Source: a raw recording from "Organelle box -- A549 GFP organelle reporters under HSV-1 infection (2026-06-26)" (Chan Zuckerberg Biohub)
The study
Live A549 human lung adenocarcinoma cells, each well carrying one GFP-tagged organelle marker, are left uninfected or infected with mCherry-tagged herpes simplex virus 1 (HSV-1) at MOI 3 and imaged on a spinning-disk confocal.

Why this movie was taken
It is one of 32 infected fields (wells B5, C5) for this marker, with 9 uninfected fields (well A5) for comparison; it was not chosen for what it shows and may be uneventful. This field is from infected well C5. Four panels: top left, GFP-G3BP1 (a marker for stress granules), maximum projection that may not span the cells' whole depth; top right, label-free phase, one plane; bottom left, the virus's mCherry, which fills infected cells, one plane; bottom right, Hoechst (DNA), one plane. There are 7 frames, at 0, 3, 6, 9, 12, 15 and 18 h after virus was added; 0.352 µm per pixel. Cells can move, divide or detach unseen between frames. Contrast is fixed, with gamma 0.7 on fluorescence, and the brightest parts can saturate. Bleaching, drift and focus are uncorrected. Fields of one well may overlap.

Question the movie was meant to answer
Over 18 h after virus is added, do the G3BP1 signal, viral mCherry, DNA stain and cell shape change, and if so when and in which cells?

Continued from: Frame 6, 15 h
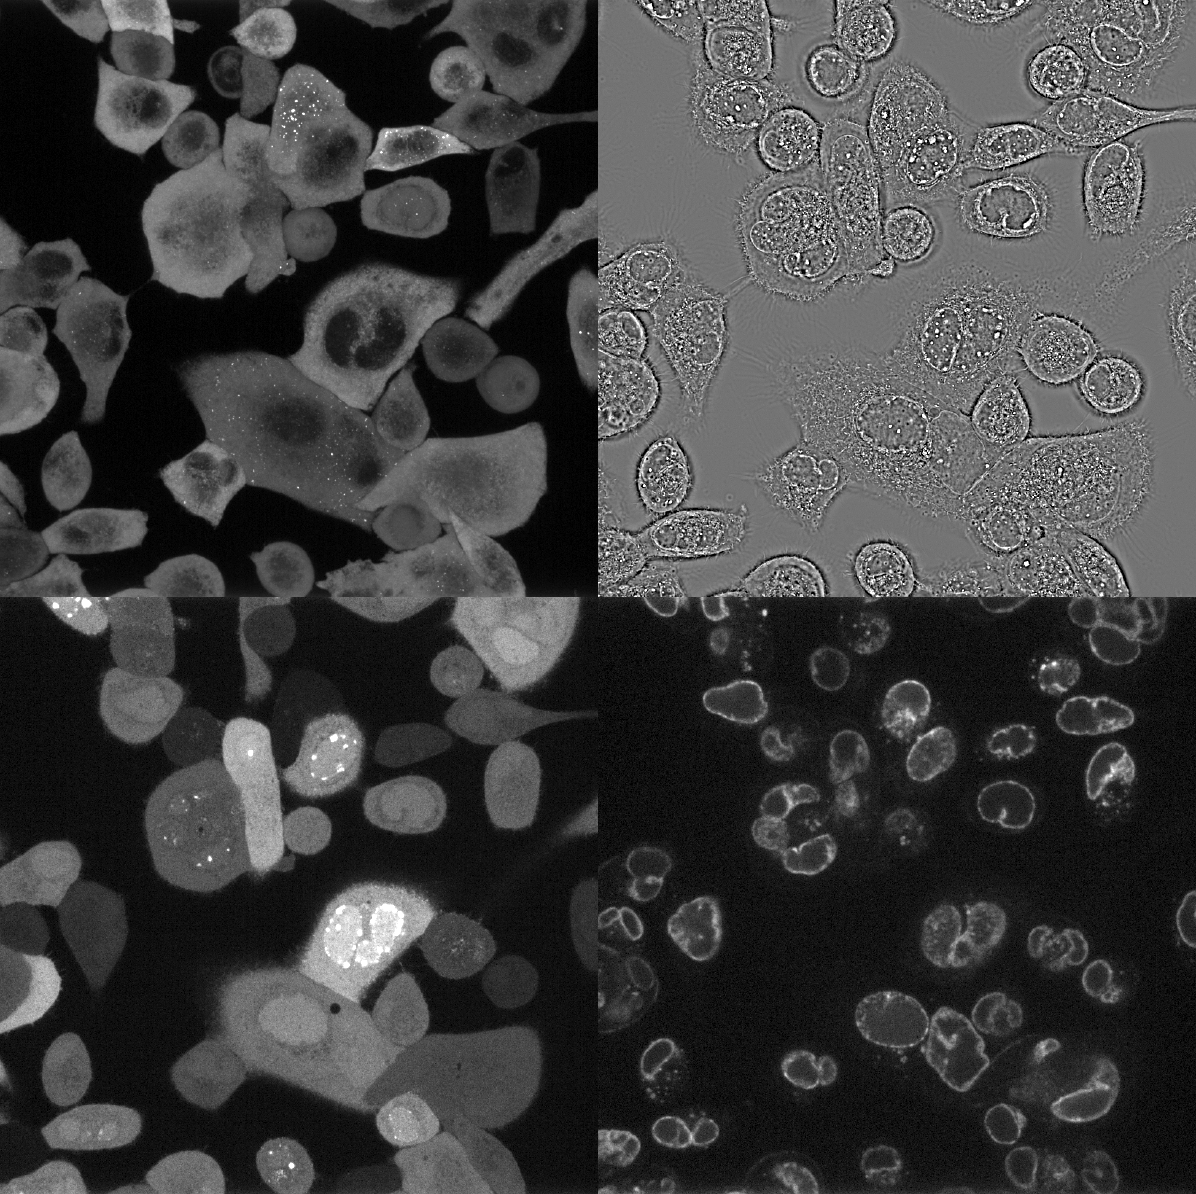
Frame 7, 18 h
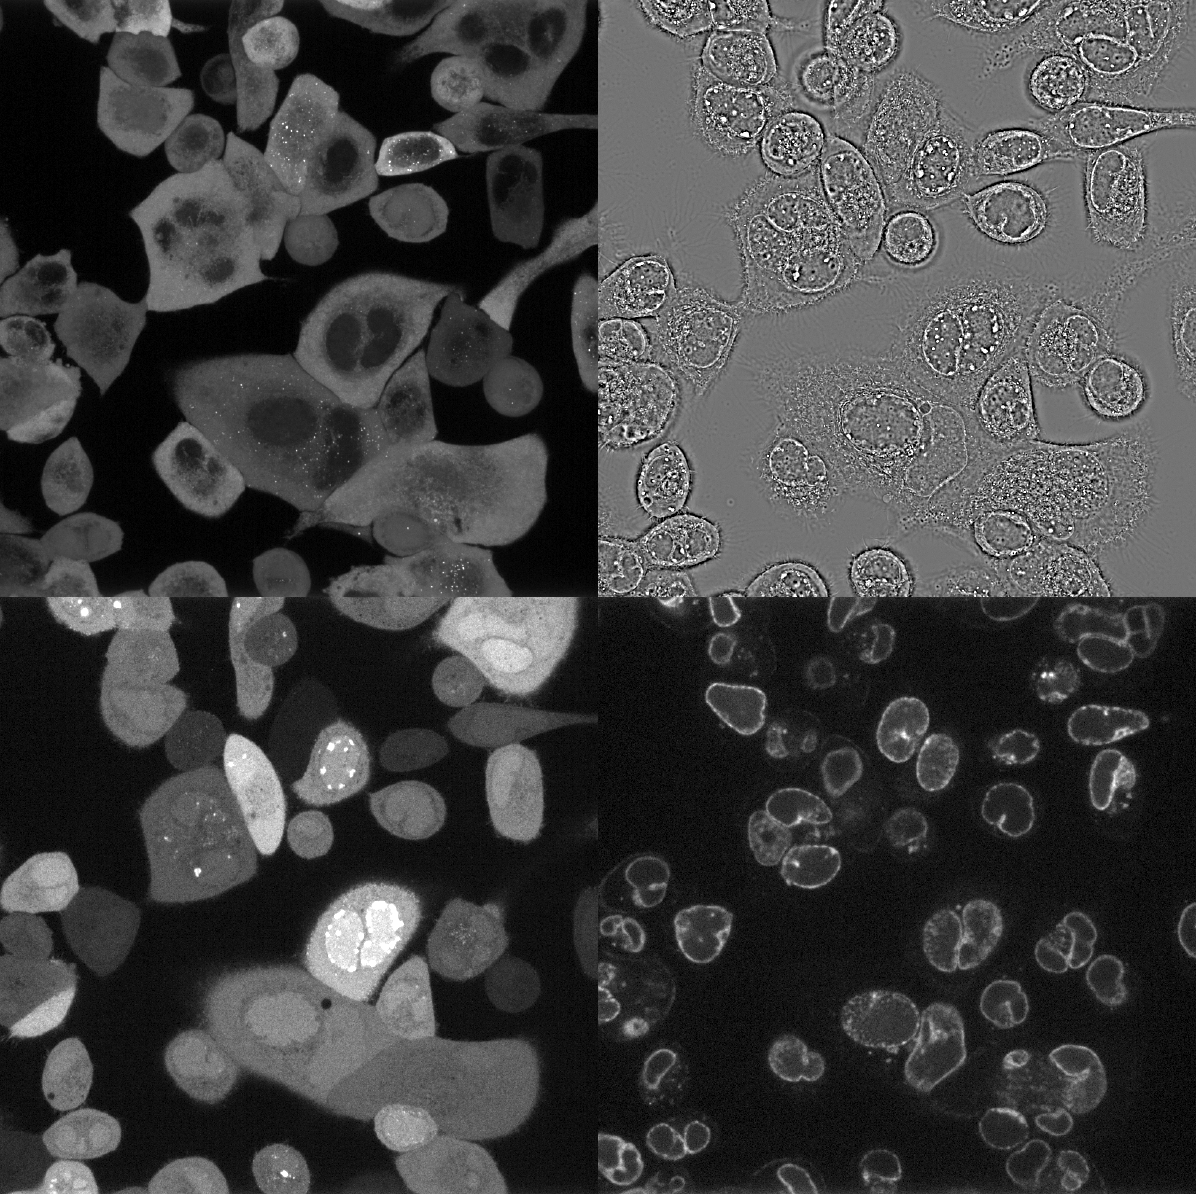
Late infection holds the cells in a retracted, non-expanding state: all cells assessed carry mCherry, though a few stay faint, the strongest expresser keeps bright clumps along both nuclear lobes, and a cell at the left edge brightens. Several rounded cells respread, but cover has barely recovered, about 61% of the field against 58% at 9 h, whereas uninfected fields have become nearly confluent with more nuclei. Infection has caused no widespread detachment by 18 h. Nuclei in the large multinucleate cell now look rounder and hollow, consistent with further replication-compartment growth, although focus may contribute.

G3BP1 level has fallen about 40% in cells since 0 h, against 3–17% in uninfected fields, so bleaching alone is unlikely; viral host shutoff is one possible cause. G3BP1 remains condensed in the granule-bearing cell above the centre and in the fused cell, where puncta now gather around the second nucleus. A cell at the bottom edge with moderate mCherry gains dozens of puncta. The strongest expresser remains nearly smooth, so mCherry level alone does not predict condensation.

As the multinucleate cell flattens, its nuclei reappear as G3BP1-poor holes, so their earlier haze was probably overlying cytoplasm. The contracted cell right of the granule-bearing pair still has nuclear-region signal.

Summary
HSV-1 takes over the nucleus for replication, while G3BP1 can condense with stalled mRNA into stress granules unless the virus prevents it. At 0 h the A549 cells form a nearly confluent sheet with dispersed G3BP1 and no viral mCherry. By 3 h many cells have retracted or rounded, before any reporter is detectable. Viral mCherry appears in a minority at 6 h, roughly half to two thirds at 9 h and nearly all by 12 h, then continues brightening in individual cells. From 6 h onward, more nuclei hollow out and chromatin collects at their rims, consistent with expanding replication compartments. G3BP1 puncta arise in a few cells: mainly one mCherry-negative cell at 6 h, weak expressers around 12 h, and some moderate expressers at 15–18 h. The strongest expresser keeps G3BP1 nearly smooth. Overall G3BP1 signal in cells falls about 40%. Several cells respread late, and most remain attached at 18 h.

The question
All four readouts change. Viral mCherry is first detectable at 6 h and reaches nearly all cells by 12 h. Nuclear hollowing is evident at 6 h and widespread by 15–18 h. Cell cover shrinks from about 88% of the field to 58% at 9 h, starting before mCherry, then barely recovers. G3BP1 dims but stays dispersed in most cells. Puncta are clear at 6 h in the cell below the centre, at 12–18 h above the centre after fainter specks, and at 15–18 h in the apparently fused cell. Three uninfected fields instead spread toward confluence, kept filled nuclei, had no mCherry and lost only 3–17% of G3BP1 signal, which supports the virus as the cause of retraction, hollowing and dimming. They come from one well and began sparser. The puncta still need confirmation as stress granules.

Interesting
First, the granule-rich cell above the centre stays about ten-fold weaker in mCherry than its touching neighbour, yet its nucleus is hollow with a chromatin rim from 12 h. Viral replication may proceed while translation is limited; confidence is moderate. Labelling viral DNA and ICP8, with phospho-eIF2α and puromycin incorporation, would test this.

Second, a granule-bearing cell apparently fuses with an infected neighbour by 9 h. Its puncta vanish, its second nucleus later hollows, and puncta return at 15 h. Another pair looks joined by 6 h, before its mCherry is detectable. Shared cytoplasm may deliver virus and temporarily suppress granules. Fusion is likely but unproven, and suppression is tentative. Mixed dye-labelled cells, minute-scale imaging and a gB-blocking antibody added after entry would test it.

Third, bright mCherry foci within nuclei coincide with prominent phase bodies, clearest in the cell beside the granule-bearing one at 15–18 h, although other nuclei hold phase bodies without mCherry foci. They could be viral assembly sites or protein aggregates. Their overlap is fairly clear, their identity uncertain. Capsid staining and correlative electron microscopy would distinguish these.

